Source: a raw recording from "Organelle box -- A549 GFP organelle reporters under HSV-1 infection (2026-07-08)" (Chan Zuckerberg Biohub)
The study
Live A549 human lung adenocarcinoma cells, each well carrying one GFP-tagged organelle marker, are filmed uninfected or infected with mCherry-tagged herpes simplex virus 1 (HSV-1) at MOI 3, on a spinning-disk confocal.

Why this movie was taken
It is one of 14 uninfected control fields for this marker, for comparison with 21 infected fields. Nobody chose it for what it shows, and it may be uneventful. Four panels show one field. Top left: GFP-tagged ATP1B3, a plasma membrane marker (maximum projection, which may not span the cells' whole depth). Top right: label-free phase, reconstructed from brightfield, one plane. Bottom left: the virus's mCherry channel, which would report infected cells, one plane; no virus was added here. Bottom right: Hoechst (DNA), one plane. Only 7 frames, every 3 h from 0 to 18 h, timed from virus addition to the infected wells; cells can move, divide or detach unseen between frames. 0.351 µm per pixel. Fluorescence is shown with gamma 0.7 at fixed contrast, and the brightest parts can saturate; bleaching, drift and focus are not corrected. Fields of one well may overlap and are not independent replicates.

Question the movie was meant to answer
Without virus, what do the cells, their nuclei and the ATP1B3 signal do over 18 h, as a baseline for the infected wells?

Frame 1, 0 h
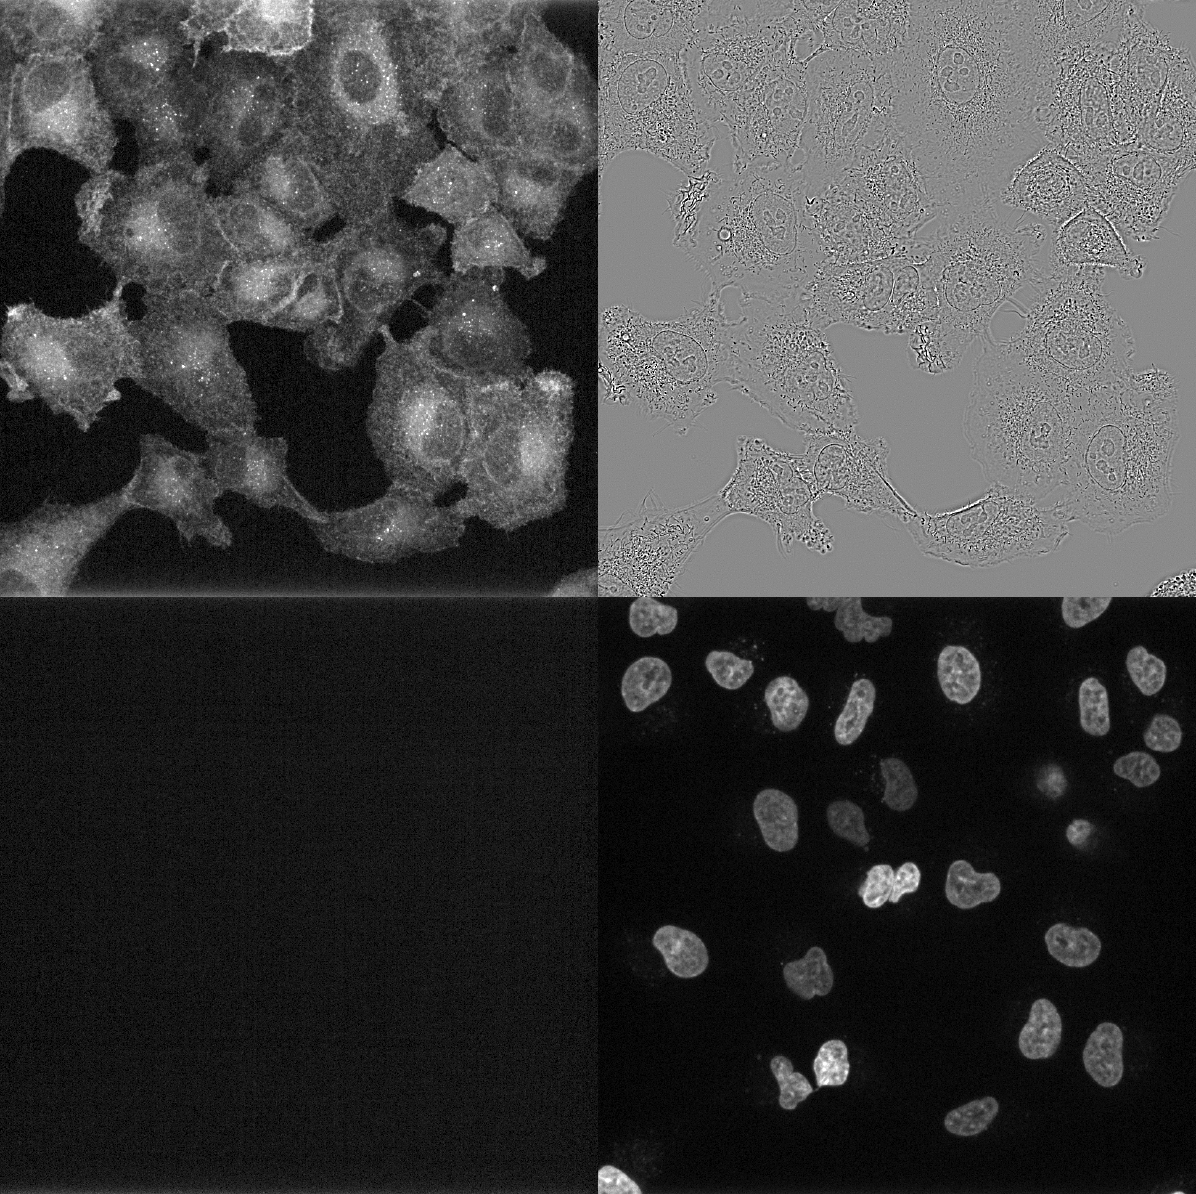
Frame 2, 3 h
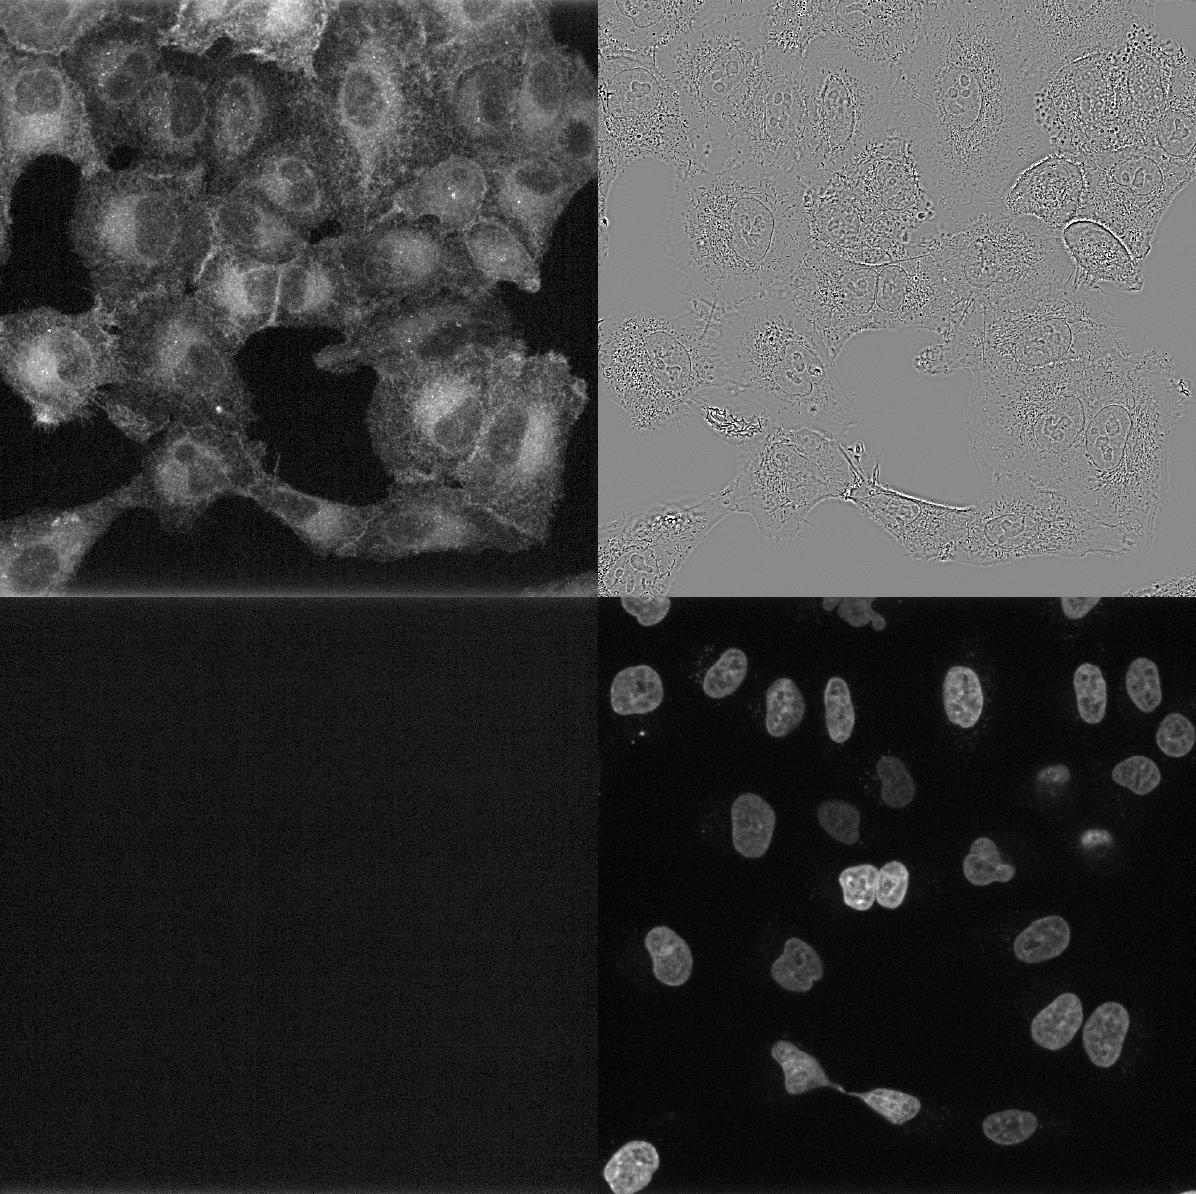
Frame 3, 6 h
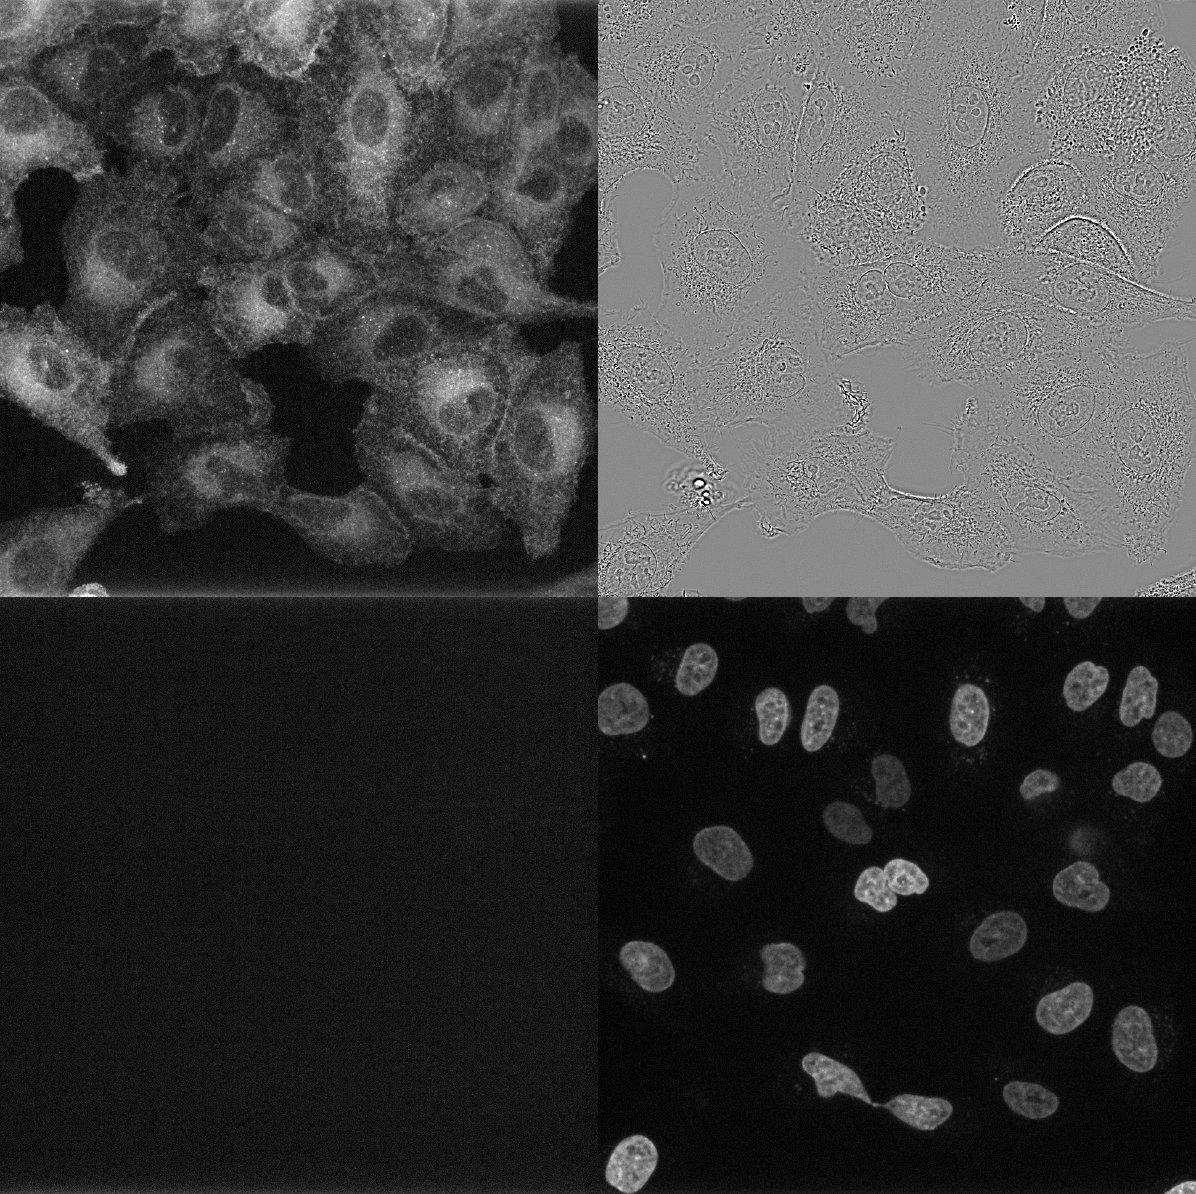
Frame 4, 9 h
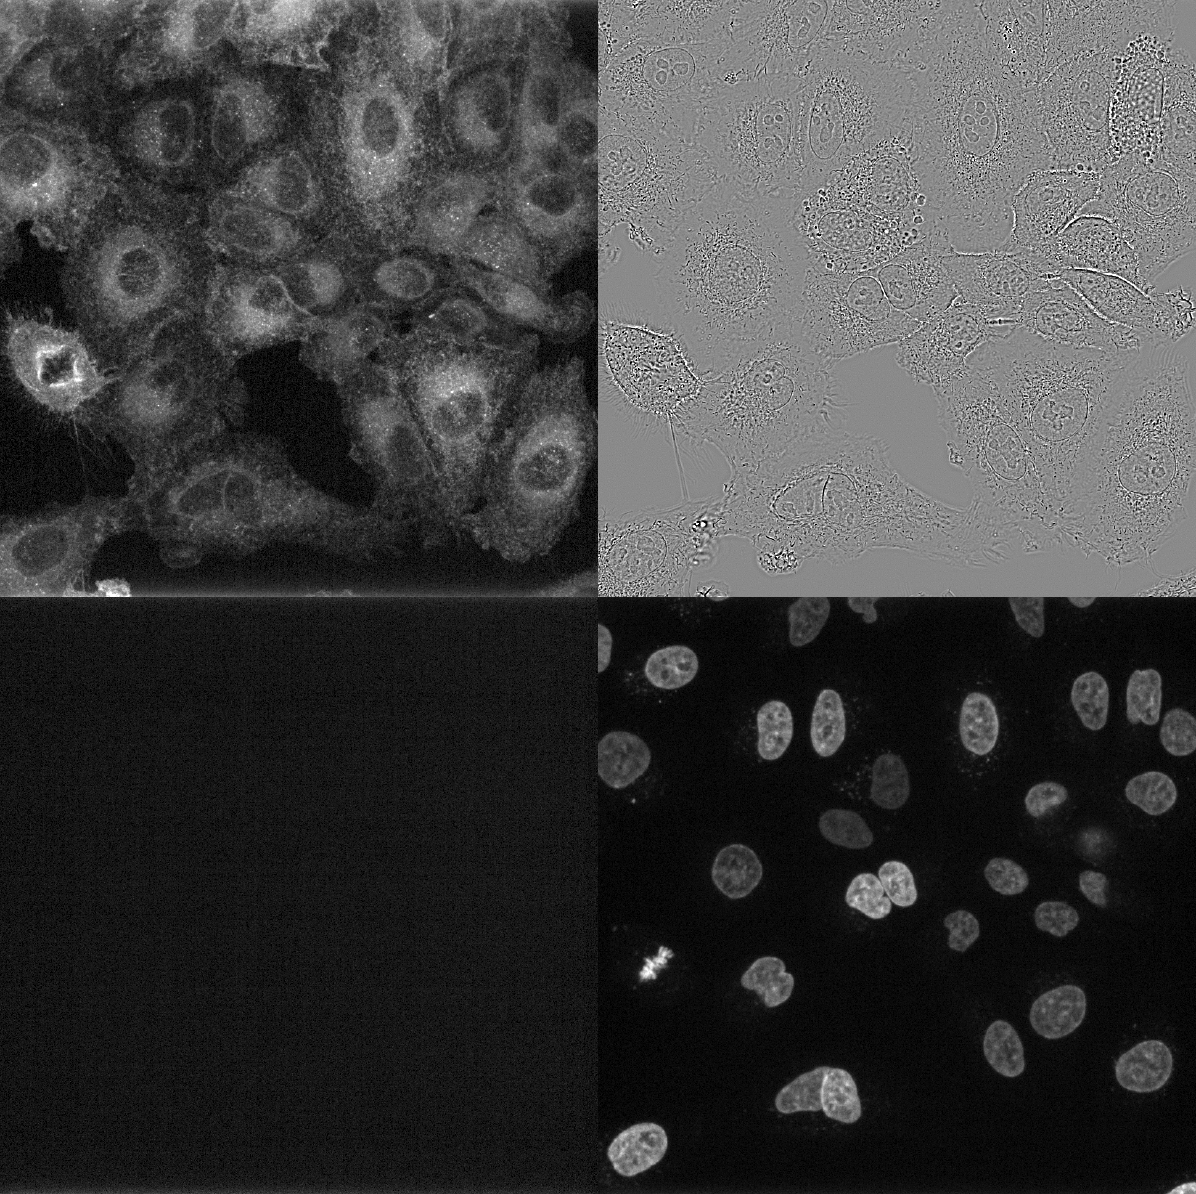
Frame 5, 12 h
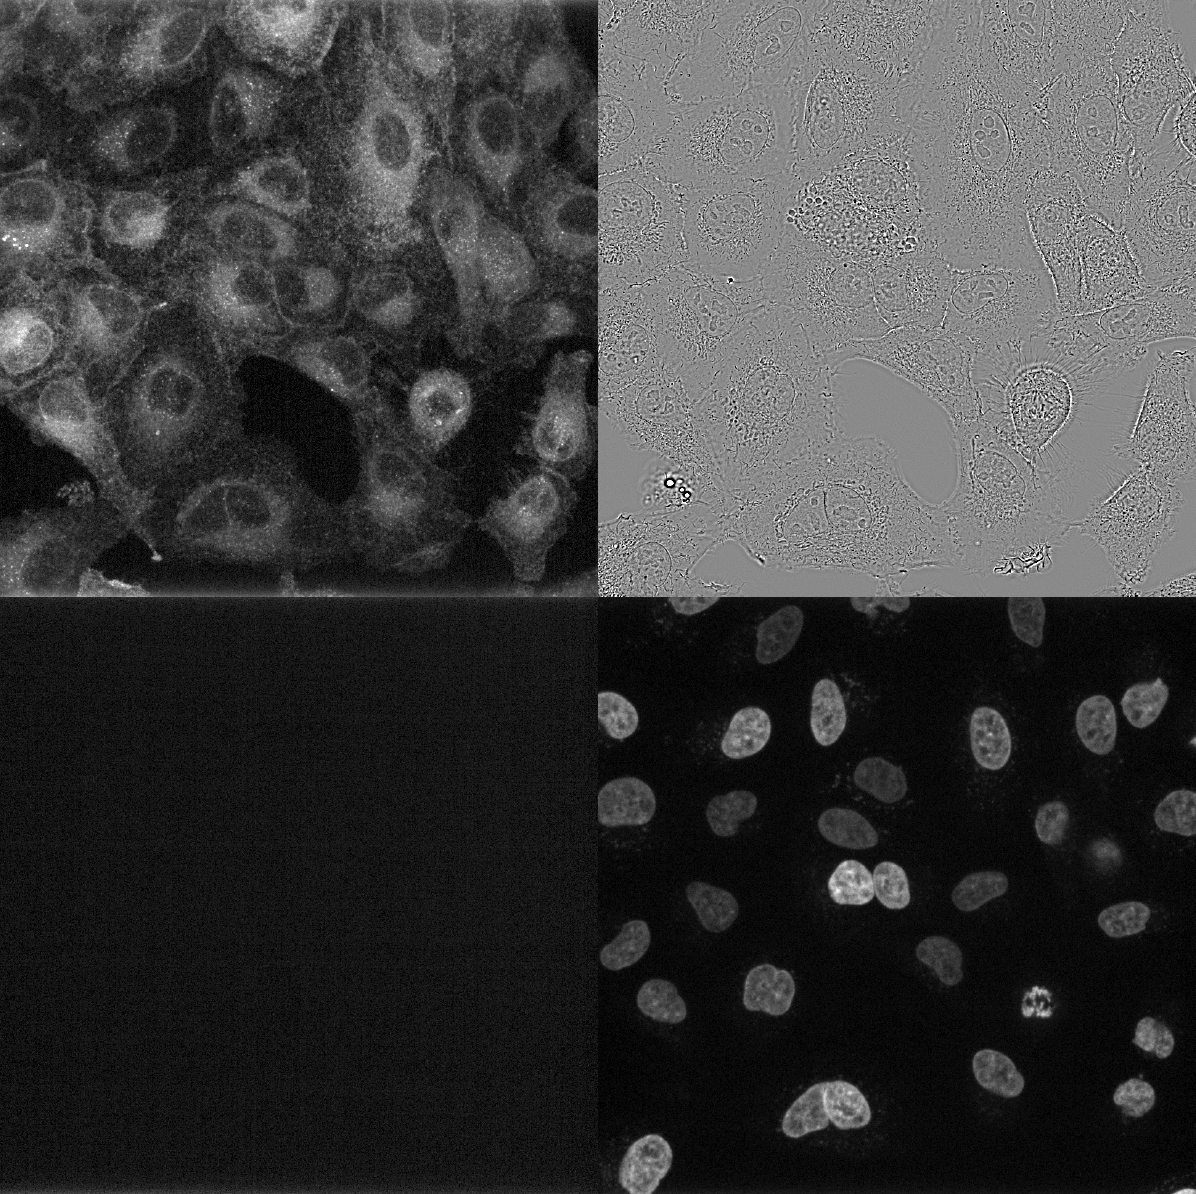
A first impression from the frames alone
Nuclei stretched apart on a chromatin bridge come back together and end as a probable binucleate cell. Seen: a DNA thread joins two nuclei at 0, 3 and 6 h. By 3 h both nuclei are teardrop-shaped and their centres have moved from about 16 to 34 µm apart. At 9 h the thread is gone and the nuclei abut inside one broad ATP1B3 outline, which holds to 18 h. Established: unresolved chromatin bridges can lead to furrow regression and binucleation. Inference: the cytoplasm stayed continuous or fused again. What stands out is the order of events: strong elongation first, then full return, with no scattering of the DNA into obvious fragments. An always-binucleate cell pulled into a dumbbell would look the same.

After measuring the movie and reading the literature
DNA-tethered nuclei reunite, probably in one cell
In uninfected lung cancer cells, two nuclei tied together by a thread of DNA moved about 34 µm apart and then came back side by side in what is probably one two-nucleus cell, and the only other widely separated tied pair found in four uninfected fields did the same.

When a dividing cell fails to separate its DNA fully, its daughters stay tied by a chromatin bridge. They may break it, keep it, or abandon division and become one cell with two nuclei. The pair in this uninfected field probably did the last.

Two limits come first. The division was not filmed, and nothing tested whether the cytoplasm is continuous. And in the main movie, loss of a membrane is not shown: signal on the bridge at 3-6 h is no stronger than the line between the nuclei at 9-15 h, and that line is as sharp, relative to its surroundings, as a real border between sister cells (ratios 1.7-2.0 and 1.9).

The events themselves are clear. A DNA thread about 1 µm wide, 19-36 SD above background, links the nuclei at 0, 3 and 6 h. Their centres go from 15.9 to 34.2 and 32.2 µm and both nuclei point toward the thread. By 9 h they abut, about 13 µm apart; at 18 h they are 20 µm apart within one broad outline. Neighbour counts are unchanged and drift is small, so a swap is unlikely. When the nuclei part at 18 h no sharp line lies between them, and perinuclear signal fills the gap instead of lying on their outer sides as at 0 h. This favours one cell.

A second pair, in well D5, follows the same order: about 14 µm apart, 28-30 µm with a thread at 3, 6 and 9 h, then 14 µm. A membrane ridge crosses the gap at 3 and 6 h. At 9 h it remains on one side of the thread but is not seen at or below it; from 12 h none is evident. Thus 2 of 2 widely separated, thread-joined pairs in four uninfected fields reunited, and 1 of 2 shows the partition go. Two infected fields gave no clear case but are a poor test.

GFP is a maximum projection, so it can blur away a thin border or superimpose folds; Hoechst is one plane, so a thread can leave focus. Neither would create a thread seen in three frames or the return of the nuclei, but either could mislead about one cell or two.

The source has no paper. Late binucleation on a persistent DNA string is known: in bleomycin-treated mammary cells, 3 of 14 did so 4.6-12 h after anaphase, and bridge tension is known to elongate nuclei. What is added is two apparently spontaneous cases in untreated A549 cells. What draws the nuclei back, and whether Hoechst or light contributes, is untested. For this dataset, two nuclei in one outline should not by itself be taken as a virus effect.

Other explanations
1. Two separate cells that only re-abut, bridge cut or hidden: about 15%. For: the 9-15 h line has the same relative strength as a real border, and a border can be faint or masked in a projection. Against: no line at 18 h; shared perinuclear zone.
2. An always-binucleate cell stretched into a dumbbell: about 12%. For: no strong membrane ridge on the bridge at 0-6 h (ratios about 1.3-1.7). Against: two cell bodies with a cleft in phase and GFP at 0 h, with perinuclear signal on opposite outer sides.
3. Re-fusion after completed abscission: about 2%; cannot be told from an open canal at 3 h spacing.
4. Identity swap or image artefact: about 1%. Five nuclei before and after, small drift, thread 19-36 SD.

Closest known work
PMC3343085 (opened, passages): nearest. Live H2B-GFP human mammary cells with bridges; in the 22 h bleomycin series (n=14), 3 became binucleate 4.6-12.0 h after anaphase by furrow regression, 4 stayed joined by a nuclear string, 5 broke the bridge. Same: late binucleation with a persistent DNA string. Differs: telomere dysfunction or bleomycin, other cells, DNA label; the passages read do not measure nuclei separating and returning. Left as new: two apparently spontaneous cases in untreated A549, with distances and, in one, a surface-membrane marker.
PMC8699595 (opened, passages): review; furrow regression is a standard outcome of bridges.
PMC12528419 (opened, passages): bridged nuclei are elongated under tension, matching the pointed nuclei; not a film of A549 reunion in the passages read.
PMC12217976 (opened, passages): BLM loss under replication stress gives binucleation.
PMC13047055 (opened, passages): fused chromosomes, bridges and daughter re-coalescence in mouse stem cells.
PMC5192180 (abstract only): abscission checkpoint failure gives binucleate cells.

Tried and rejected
Border test in bands along the contact: does not separate one cell from two in the main movie at 9-15 h. Outside the nuclei the known sister border also falls to about 1.3-1.6 in most bands, so the line stopping at the nuclear edge is not evidence for one cell; I withdraw that argument. A second abutting pair in the main field, first thought to be a binucleate comparator, gave 1.9-3.0 with a line that seems to run on past the nuclei at 12 and 15 h, so it may be two cells and was not used.
Absolute ridge contrast made the midline look weaker than the border (0.10-0.12 against 0.20-0.23), but the ratio is equal, because the sisters are brighter; in D_5_0 at 15 h absolute contrast is 0.23.
Thread detector: finds the main pair at 3 and 6 h and D_5_0 at 6 and 9 h, misses main 0 h and D_5_0 3 h; other calls by eye are edge items or touching, lobed or blurred nuclei.
Chance of reunion: 8 of 533 pair-steps at 28-36 µm fell to <=17 µm in 3 h, two of them involving D_5_0 pair nuclei (one a doubtful 0 h link); it missed the main pair. Indicative only.
Summed Hoechst as ploidy: single plane, drifting intensity; rejected.

